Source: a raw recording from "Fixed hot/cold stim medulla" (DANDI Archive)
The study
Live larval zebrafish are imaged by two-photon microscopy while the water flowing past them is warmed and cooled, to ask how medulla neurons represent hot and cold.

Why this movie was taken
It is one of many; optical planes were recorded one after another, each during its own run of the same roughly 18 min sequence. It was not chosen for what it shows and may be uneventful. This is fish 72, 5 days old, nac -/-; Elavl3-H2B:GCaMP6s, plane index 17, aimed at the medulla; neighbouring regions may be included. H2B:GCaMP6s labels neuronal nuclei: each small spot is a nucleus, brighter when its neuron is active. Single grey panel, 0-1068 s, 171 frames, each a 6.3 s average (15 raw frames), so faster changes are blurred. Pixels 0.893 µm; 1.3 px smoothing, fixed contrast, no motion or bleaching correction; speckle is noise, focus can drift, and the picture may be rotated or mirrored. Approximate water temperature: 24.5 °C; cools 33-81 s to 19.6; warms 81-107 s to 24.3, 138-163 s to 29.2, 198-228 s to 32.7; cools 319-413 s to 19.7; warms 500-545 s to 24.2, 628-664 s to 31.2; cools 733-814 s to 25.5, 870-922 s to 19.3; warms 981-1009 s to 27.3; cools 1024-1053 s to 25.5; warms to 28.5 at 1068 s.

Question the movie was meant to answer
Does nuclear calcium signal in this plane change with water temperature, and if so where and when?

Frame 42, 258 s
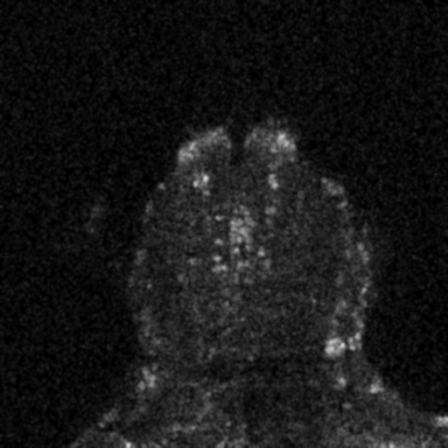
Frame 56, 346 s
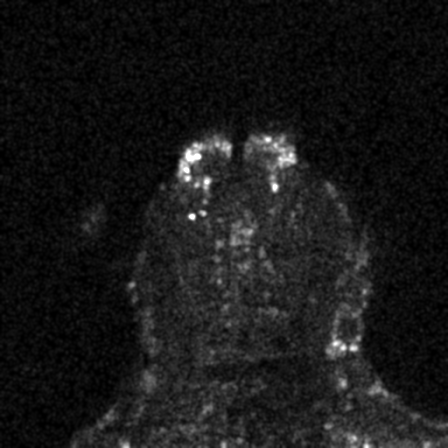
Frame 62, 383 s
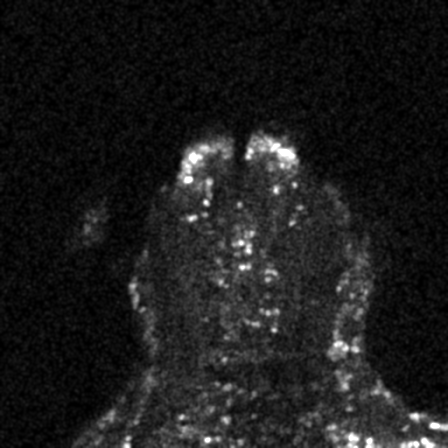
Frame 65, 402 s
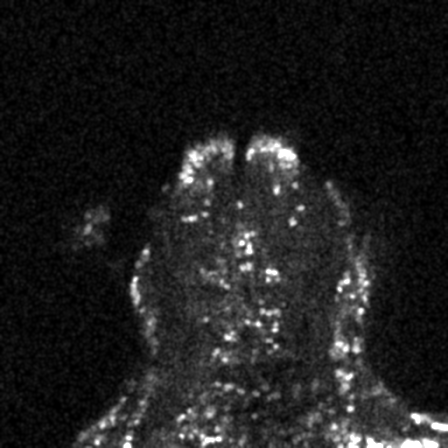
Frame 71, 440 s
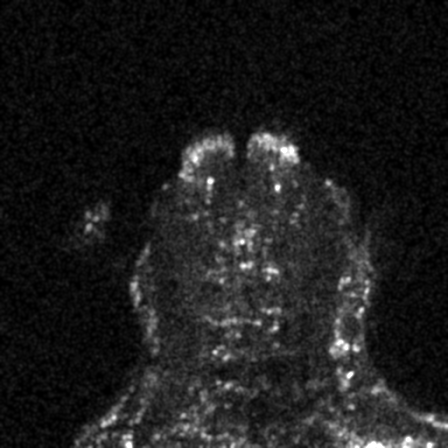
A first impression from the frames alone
One-sided column fires in brief bursts, each time during warming. Seen: the column is bright at 214 s, 653-660 s and 1068 s, always on the same side and always during warming. The first two bursts are gone within about 20 s. At 635 s the lobes and the chains ahead of them look much as they do at 214 and 1068 s, yet the column is dark, so depth alone probably does not expose it. Inference: these could be premotor or reticulospinal neurons active in an attempted turn that warming makes more likely. A fixed side would imply a turn bias or a tilted plane. A fast roll within a 6.3 s average remains possible.

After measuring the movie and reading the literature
One-sided hindbrain bursts as water gets hot
In one larval zebrafish the same group of nerve cells on one side of the hindbrain flashed three times in 18 minutes, each time while the water was warming and above 28 °C, and a second fish showed similar flashes on either side; this may be the brain commanding turns, but no movement was recorded to prove it.

Untested first: no tail or nerve record, raw frames, neighbouring plane or atlas registration was available, so whether this is a turn command is an inference.

Fish brains steer by switching on descending hindbrain neurons on one side. In this recording a column of nuclei left of the midline in a deep hindbrain plane behaves as such neurons might. Dorsal planes show spinal cord at the top and cerebellum and tectum below, so up is caudal; that the column is ventral is my inference.

The observation holds. The column lights at 214, 653-659 and 1068 s, and templates from a single event rank the other events above every non-event frame. The nuclei repeat (map correlation 0.53-0.74), with 15-26 on the left against 1-3 on the right at the peaks.

The timing needs narrowing. All 3 episodes fall in warming above 28 °C, but only 3 of 7 warming ramps, and 3 of the 4 that pass 28 °C, had one. Hot holds had none. The chance estimates (0.011 and 0.0003) used criteria picked afterwards.

Movement is an unlikely sole cause. Warming shifts the image 2-4 px, yet the largest shift leaves the column dark, and frames that match best elsewhere lack it. True depth was not measured, and a quick roll hidden in a 6.3 s average is not excluded. Averaging alone cannot make the same discrete nuclei return.

Fish 88, at what looks like the same level, had a left cluster at 163-170 and 214 s and a right one at 653 and 1068 s. That favours a left-or-right choice over a fixed tilt. It is an imperfect repeat: its left cells respond as strongly in the cold, one episode runs just past the ramp, and the wider field was two-sided in the right-hand episodes.

Several results go against me. The same nuclei brighten in the cold. Late cooling is also left-weighted in fish 72 (15 against 2 nuclei). All 29 frames passing a one-sided count in three fish are left, which could mean a shared tilt or one-sided flow; I give that 20% and the motor reading 60%.

The nearest known work maps one-sided, turn-related hindbrain activity (PMC4841782) and shows ventromedial spinal projection neurons active for ipsilateral turns (PMC3752323). Warm larvae turn more often (PMC8456632). What is left as new is modest: one-sided bursts at rising heat in one fish, with partial support from a second. The record reports no results, and I found no paper showing it.

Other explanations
1) Lateralised sensory response or shared rig asymmetry (one-sided water flow, one-sided heat input, tilted plane favouring left nuclei): about 20%. For: all 29 one-sided frames counted in three fish are left. Against: right clusters at 653 and 1068 s in fish 88; a comparable ramp gives nothing in fish 72. 2) Spontaneous turning-circuit activity unrelated to heat: about 10%. Warming is 22% of frames and warming above 28 °C 6.4%, giving 0.011 and 0.0003 for three events, with criteria chosen after seeing the data. 3) Slow focus shift or displacement exposing one side: about 5%. The image moves 2-4 px with warming, but the column is dark at larger (3.7 px, 1005 s) and similar shifts (157-163, 666 s), and the ten best-matched frames per event give left-right differences of 3.5-11.4 against 16.7-29.1. That match is lateral-image similarity (correlation 0.92-0.94), not a measured depth. 4) Quick roll or jerk within one 6.3 s average: about 5% as sole cause. Sharpness does not drop specially at events, but raw frames were not available, so it is not excluded.

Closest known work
Nearest: PMC4841782 (opened, passages read): H2B-GCaMP6f whole-brain maps of turn-related activity, including rhombomeres 4-6, ventral hindbrain overlapping the reticulospinal system and inferior olive. Same: one-sided hindbrain activity at turns. Differs: spontaneous fictive behaviour with motor records, no heat. PMC3752323 (opened, passages read): RoV3/MiV1/MiV2 active for ipsilateral turns, silent for contralateral; visual and spontaneous turns, no heat. PMC10171858 (opened, passages read): left/right turning circuit (ARTR) at steady 18-33 °C, faster alternation when warm; other region. PMC8456632 (opened, passages read): turn fraction 0.3 to 0.8 over 18-33 °C; behaviour only. PMC12151342 (opened, passages read): heat raises swim vigour, mixed thermal/motor neurons; no lateral ventral column. PMC12119039 and PMC6134141, opened, passages read: reticulospinal anatomy and a locomotor hindbrain stripe with visual stimuli. Left as new: only that one-sided bursts occur at rising heat in this region, in 3 episodes of one fish and, more weakly, 4 of another.

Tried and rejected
Displacement, best-matched frames, sharpness, saturation, duplicates and a mirror ROI: none explains the column, but no depth measurement or raw frame was available. The projection/averaging question: each frame is a plain 15-frame mean of one plane, not a projection; averaging cannot create a repeated set of discrete nuclei, but it hides fast roll and the true onset, and the excerpt's end cuts the third burst. 'Every warming' rejected (3 of 7 ramps). Fixed side as a general feature not supported (fish 88 shows both sides), yet one-sided counts favour left in all three deep movies, which I could not explain. Whole-tissue left/right counts did not isolate the events in dorsal planes. Fish 88's frames 25 and 101 are broad and two-sided and were not counted.

